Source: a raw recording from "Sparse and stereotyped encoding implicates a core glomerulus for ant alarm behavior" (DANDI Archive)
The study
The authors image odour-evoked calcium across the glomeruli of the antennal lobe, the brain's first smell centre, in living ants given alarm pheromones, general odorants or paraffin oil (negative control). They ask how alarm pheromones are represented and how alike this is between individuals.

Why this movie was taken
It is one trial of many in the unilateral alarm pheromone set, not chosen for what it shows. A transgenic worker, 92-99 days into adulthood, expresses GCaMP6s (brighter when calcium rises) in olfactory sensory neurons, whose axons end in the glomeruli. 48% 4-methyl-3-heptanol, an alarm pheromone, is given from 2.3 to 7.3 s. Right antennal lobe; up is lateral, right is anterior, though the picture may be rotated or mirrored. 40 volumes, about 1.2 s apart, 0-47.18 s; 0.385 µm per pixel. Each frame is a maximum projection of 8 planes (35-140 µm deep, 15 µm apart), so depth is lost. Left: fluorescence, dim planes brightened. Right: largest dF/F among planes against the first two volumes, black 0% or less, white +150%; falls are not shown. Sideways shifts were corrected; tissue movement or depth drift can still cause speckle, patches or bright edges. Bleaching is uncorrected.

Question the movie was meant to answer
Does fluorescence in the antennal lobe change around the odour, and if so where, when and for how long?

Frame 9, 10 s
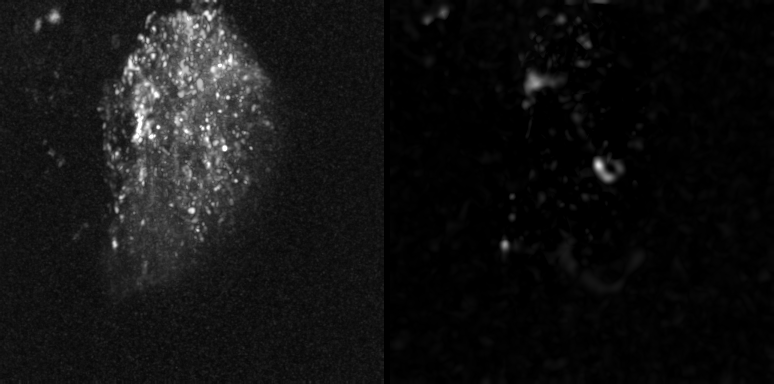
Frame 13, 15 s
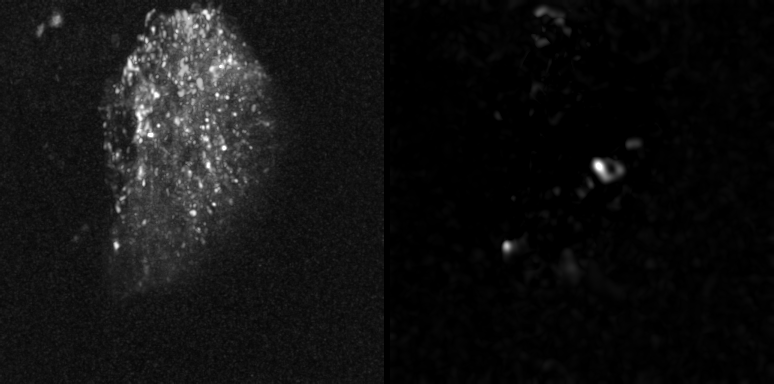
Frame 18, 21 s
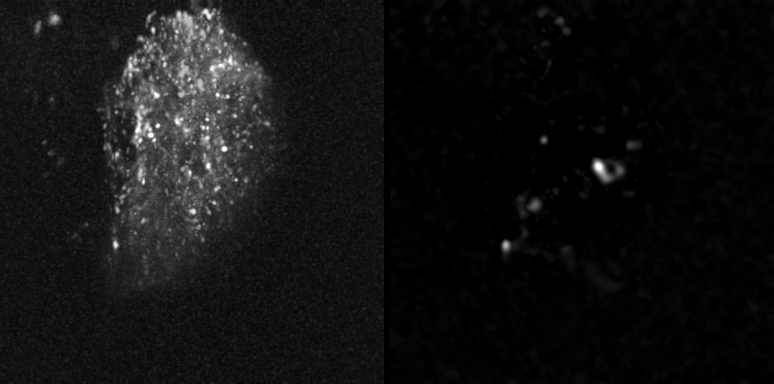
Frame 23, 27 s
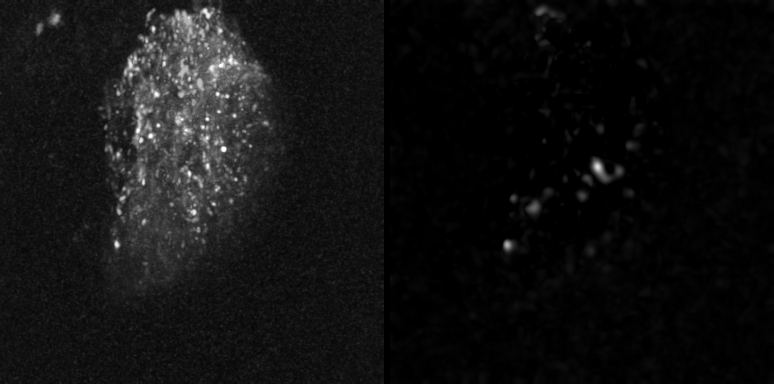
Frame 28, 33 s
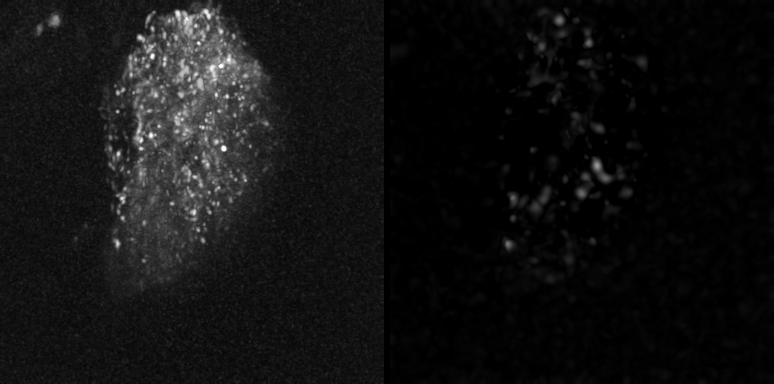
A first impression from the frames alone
Sensory input starts around nominal odour end, keeps growing for about 10 s, then recovers over about half a minute. Frames: the ring's dF/F is absent at 7 s, is a small crescent at 8 s, peaks near 17 s and fades slowly at one site until it is lost in speckle by 47 s. Known: GCaMP6s in terminals that had stopped firing should fall within a few seconds, so indicator decay alone does not explain a rise that continues after a 5 s pulse. Inference: lingering pheromone, slow receptor deactivation, prolonged firing, slow calcium extrusion or release from presynaptic inhibition could make this input a lasting trace of alarm. The notes report the same ring in a repeat trial, which argues against chance movement.

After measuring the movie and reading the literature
Slow, lasting alarm-odour signal in one glomerulus
In the smell centre of living raider ants, a small spot brightens late around a 5-second puff of one alarm odour and fades over tens of seconds, in 5 of 5 recordings from 4 ants, but odour lingering in the apparatus was not measured and could explain it.

What cannot be tested comes first: there is no odour-concentration trace, antennal recording, paraffin-oil movie, separate planes or behaviour. The cause of the slow signal is therefore open.

What is seen is firm. In 5 of 5 movies of 4-methyl-3-heptanol, from 4 clonal raider ants, the strongest blindly selected spot in the antennal lobe lies at a similar place, reaches 30% at about 8 s and falls by half only at 28-36 s. In this movie it is a ring, the first of 37 local peaks, holding 60% of its peak at 22-28 s. Dividing raw fluorescence by its surround gives the same tail in 4 of 5 movies; the 12% movie is the exception. It does not follow image displacement here. It is absent at that place in the one movie with another odour in this ant.

The first reader's time course needs correcting. The ring rises within 3-4 s and is then flat (0.008 +/- 0.020 of peak per second from 10.9 to 16.9 s). The 17 s 'peak' is a noisy point, with the brightest pixels clipped. The long recovery stands: a 5 s drive needs a time constant near 16 s.

Two ordinary causes suffice. The laboratory's own methods describe a 3 s delay and take frames 9-14 as peak, and odours sticking to tubing have mimicked sustained pheromone responses in moths. In flies, a 5 s odour triggers a delayed, store-dependent calcium component in sensory terminals with responses lasting 40-90 s.

Some measurements weaken a special role for this ring. 6-methyl-5-hepten-2-one lights another site in the same ant at about 4 s that also persists beyond 20 s. In the main trial one early patch ends by 12 s, but a second early site lasts as long as the ring. The contrast between brief early and lasting late sites is clear in 2 of 5 movies only. It argues mildly against an odour tail alone, but adaptation at the brief site would also do it.

The display takes the largest of 8 planes, clips at +150% and hides falls. It could merge neighbours or flatten the peak, but is unlikely to invent the same spot five times.

The source paper could not be opened. The companion paper describes two glomeruli, PG_b and PG_a, responding to this odour and, by its caption, plots their time courses with these 90-day ants. The ring is probably one of them (inference). What remains new is a set of onset and decay numbers for a known kind of slow response; a 'lasting trace of alarm' is untested.

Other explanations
Probabilities sum to 1.
1. Odour tail and slow terminal calcium together, 41%. For: late onset and long decay are both covered. Against: neither part is measured.
2. Lingering odour alone, 23%. For: slow course at 12% and 48%; a second, early site in the main movie is also long; precedent in a check. Against: patch gone by about 12 s in 2 of 5 movies.
3. Slow terminal calcium alone, 21%. For: fitted tau 12-22 s in 4 of 5 movies, precedent; fly terminal calcium differs from antennal firing. Against: late onset; 16005003 does not fit this simple form (tau 32 s with RMSE 15%, or a long drive).
4. Prolonged firing or release from presynaptic inhibition acting as an alarm trace, 8%. For: ring begins after an early patch in 2 of 5 movies. Against: no rebound after the plateau; firing, inhibition and behaviour untested.
5. Indicator decay or display clipping alone, 4%. Against: unclipped pixels keep the tail, and a fast indicator needs 17-27 s of drive.
6. Motion, depth drift or projection artefact, 3%. Against: strongest peak at a similar place in 5 of 5 movies and no link to displacement in the main movie. A moderate correlation with image decorrelation in 16005003 (0.45) speaks for some contamination there.

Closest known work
Nearest for this system, PMC11265976 (opened): same laboratory, indicator, odour and reused 90-day data; stereotyped PG_b/PG_a responses, time series plotted per caption. Left as new: only explicit onset, plateau and decay numbers.
Nearest for the mechanism, PMC3226658 (opened): Drosophila sensory-neuron terminals, 5 s odour, delayed second calcium component from stores, responses about 40-90 s. Differs: fly, other odours, GFP-aequorin. Left as new: an ant case, mechanism untested.
PMC5960692 (opened): fly sensory axons with 'prolonged' responses outlasting a 10 s detector-verified odour; post-odour patterns did not predict odour identity.
PMC11449909 (opened): earlier sustained moth pheromone responses attributed to tubing adsorption; some sustained activity remains. Firing, not terminal calcium.
PMC6581506 (opened): fly terminal calcium stays sustained during stimulation, unlike firing.
PMC9941220 (opened): behaviour and antennogram to this pheromone in this species; no glomerular kinetics.
PMC10334690 (source): could not be opened. PMC3499765, PMC4994068, PMC2841603: search abstracts only.

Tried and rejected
Rejected: motion in the main movie, bleaching, circular mask choice, fast indicator with a 5 s drive, growth to 17 s (slope within about 1.5 standard errors of zero in 5 of 5; largest 16000878, 0.019 +/- 0.013).
Went against the finding or my reading: (a) no 10 s growth; (b) long persistence also at another site for another odour in the same ant, with prompt onset; (c) a second early site in the main trial lasts as long as the ring, so 'early is brief, late is long' is not a rule; (d) the early/late contrast fails in 16005003 (adjacent patch lit at frames 5-7) and in 15998040 (whole-lobe speckle from about 2 s); (e) left-panel tail not confirmed in the 12% movie; (f) 16005003 has a second step near 20 s and may merge neighbouring glomeruli.
Projection, averaging, excerpting: each pixel is the largest of 8 of 33 planes, clipped at +150% with falls hidden. This can merge glomeruli at different depths, flatten a peak, hide inhibition and exaggerate a ring shape; planes within a volume can differ by up to 1.2 s, so onset differences under one frame mean nothing. It is unlikely to create a compact site in 5 of 5 movies; the ring-versus-patch gap is about 2-3 frames. A two-volume baseline makes absolute dF/F noisy. Searches for the source text failed.

